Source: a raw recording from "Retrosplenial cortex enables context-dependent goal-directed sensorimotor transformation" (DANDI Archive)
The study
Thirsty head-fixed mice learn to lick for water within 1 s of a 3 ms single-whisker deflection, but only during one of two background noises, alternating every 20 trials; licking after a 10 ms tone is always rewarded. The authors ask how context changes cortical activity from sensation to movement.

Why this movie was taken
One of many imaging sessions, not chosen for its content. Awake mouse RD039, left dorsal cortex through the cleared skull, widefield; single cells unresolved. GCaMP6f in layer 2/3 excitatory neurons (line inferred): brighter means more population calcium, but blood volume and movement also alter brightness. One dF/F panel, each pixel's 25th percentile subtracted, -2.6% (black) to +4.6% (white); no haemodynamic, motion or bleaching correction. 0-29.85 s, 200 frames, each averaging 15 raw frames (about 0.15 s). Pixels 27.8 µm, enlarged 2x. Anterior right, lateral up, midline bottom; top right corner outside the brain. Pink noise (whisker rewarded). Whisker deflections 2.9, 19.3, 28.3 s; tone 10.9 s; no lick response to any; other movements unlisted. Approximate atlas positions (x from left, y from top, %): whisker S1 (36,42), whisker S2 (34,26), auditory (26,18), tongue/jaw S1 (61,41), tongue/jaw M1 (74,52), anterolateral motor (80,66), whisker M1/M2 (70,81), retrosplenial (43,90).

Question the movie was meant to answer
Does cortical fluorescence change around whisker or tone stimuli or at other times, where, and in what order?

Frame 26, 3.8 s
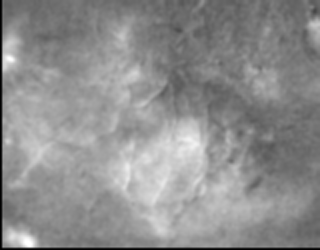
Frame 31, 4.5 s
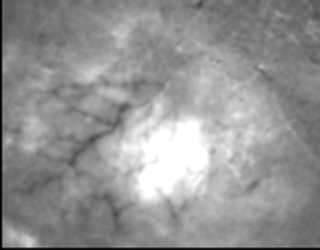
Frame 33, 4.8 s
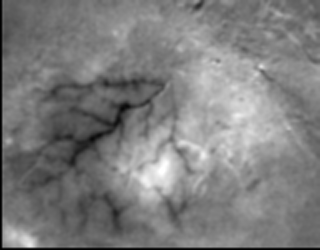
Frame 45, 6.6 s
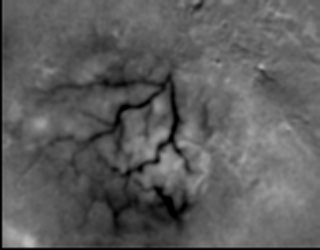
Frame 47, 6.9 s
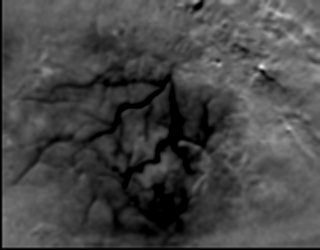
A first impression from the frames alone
One compact site behind whisker S1 activates repeatedly and outshines whisker S1 after the first deflection. The focus that saturates at 3.3 s, 0.4 s after the deflection, seems to return at nearly the same place at 10.9, 13.3-13.5, 17.0-17.1, 18.8 and 23.9 s. The notes call it loosely parietal or visual and treat each event separately. It is barely present after the 19.3 s deflection, when whisker S1 and S2 clearly respond, so it is not simply part of the evoked map. Its position fits a rostrolateral visuo-tactile area or posterior barrels, which other work links to both whisker and visual input. A recurring node that joins one whisker response but not another could reflect movement or state rather than the stimulus.

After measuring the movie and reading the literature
Recurring cortical hotspot behind the whisker map
In two recordings of one mouse, a small spot of cortex just behind the whisker-touch area lit up 12 times in the same place, and only 3 of those followed a whisker flick, so a link to the flick is not shown.

What would decide the matter is missing: there is no video of the whiskers or body, no correction for blood volume and no map of visual or single-whisker areas. What can be said is where and when the focus appears.

A compact focus behind the whisker area is real in this mouse. I count 7 round bouts in this clip, of which 5 are clear, and 5 in the second clip of the same animal, at the same place relative to the vessels. After the first deflection it rises from 1.6% to 4.2% in one frame and then reaches the display limit, while S1 peaks at 3.3%. Most of the 3.3 s frame's focus is clipped, but the 3.0 s frame is not.

Several listed returns need correcting. The 17.0 s patch is elongated and about 7 pixels away, the marks at 15.45-15.75 s are vessel streaks, and the event at 10.9 s began before the tone. The vessel contributes to the events near 11 and 23.9 s, but hardly to those at 3.0 and 13.0 s or in the second clip. Other places recur as often.

Is it part of the whisker response? At 19.3 s S1 and S2 respond while the site falls, and at 28.3 s it shows nothing. Only 3 of 12 bouts start within a second after a deflection. Yet 3 of 5 deflections are followed by a bout, and all five together give p=0.021 in contrast, though 0.12 in raw signal. Without the event by which the site was chosen, p is 0.16 and 0.48. Drive by the deflection is therefore neither shown nor excluded. The rise seems to begin slightly before S1, but that lead is about two standard deviations at 0.15 s resolution.

Movement is also open. Flicker outside the brain is ordinary before the bouts of this clip, but high around two bouts of the second clip, and it is a poor stand-in for whisking. The one GFP mouse shows no such focus. In three other GCaMP mice, none of 6 deflections raises the nominal position above the 95th percentile, though these mice were not registered individually.

I favour ongoing activity of anterior visual or parietal cortex that sometimes coincides with whisker responses. The area name is inferred. The passages of the source paper I read do not describe it. The nearest paper I opened, PMC12436497, already shows that anterior rostrolateral cortex responds to whiskers; ongoing activity is known to add to sensory responses. What is left is one mouse's single-trial example of a known kind. Averaging could blur its timing but not create the focus.

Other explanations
1. State-gated secondary whisker response in rostrolateral area (about 17%). For: 3 of 5 deflections followed by a bout; the largest rise is 3.0 s. Against: absent at 19.3 and 28.3 s; latency about 0.1 s in one clip and 0.4-0.7 s in the other; leave-one-out p=0.16.

2. Response to the mouse's own whisking or body movement (about 12%). Not testable without video. For: flicker outside the brain follows the first event (from 3.3 s), and it is high near 18 and 22.5 s in the second clip (92nd and 98th percentile, median 90th). Against: in the main clip flicker before bouts is at the 70th-78th percentile against a median of 72nd; correlations are -0.14 and 0.16; no focus during the flicker at 27-29.8 s. The flicker is a poor measure of whisking.

3. Vessel or haemodynamic artefact (about 6% for all; it explains part). For: the branch ends beside the site; streaks at 15.45-15.75 s; vessel regression cuts 23.85 s from 0.93 to 0.67 and 10.95 s from 0.85 to 0.67. Against: 3.0 s (1.41 to 1.40), 13.05 s (1.14 to 1.09) and second-clip events (1.25 to 1.25) barely change; no round focus in the one GFP mouse. No true correction was possible.

4. Posterior barrels rather than visual/parietal: cannot be separated without maps.

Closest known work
Nearest: PMC12436497 (opened, passages): widefield calcium imaging; anterior RL, posterior to S1, responds to whisker rows A-C, sometimes weakly in individuals. Same: location relative to S1. Differs: 50 Hz multi-whisker stimulation and retinotopic maps; no recurring focus outside stimulation in the passages read.

PMC7142160 (opened, passages): RL is active before touch in expert mice and precedes barrel cortex. Differs: averaged trials, texture task.

PMC6510533 (opened, passages): ongoing fluctuations add to sensory responses and explain much trial-to-trial variance. Differs: visual task, broad bilateral fluctuations.

PMC5958066 (abstract only): layer 2/3 parietal neurons represent texture touch.

Left as new: only the single-trial description of one recurring compact focus in one mouse.

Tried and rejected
Saturation as the cause: rejected, the unclipped 3.0 s frame shows the focus. Vessel as the whole cause: rejected for the round events, accepted for streaks at 15.45-15.75 s. Brain movement in the image: not supported by the flicker measure, but real whisking is untested. Uniqueness of the site: rejected. Stimulus locking: p=0.021 in contrast with the defining event, 0.16 without it. Processing: averaging 15 frames limits order to 0.15 s and blurs onset; subtracting each pixel's 25th percentile shifts levels but cannot create a rise within a clip; there is no projection; the short excerpts limit the counts. The first script failed on an import.

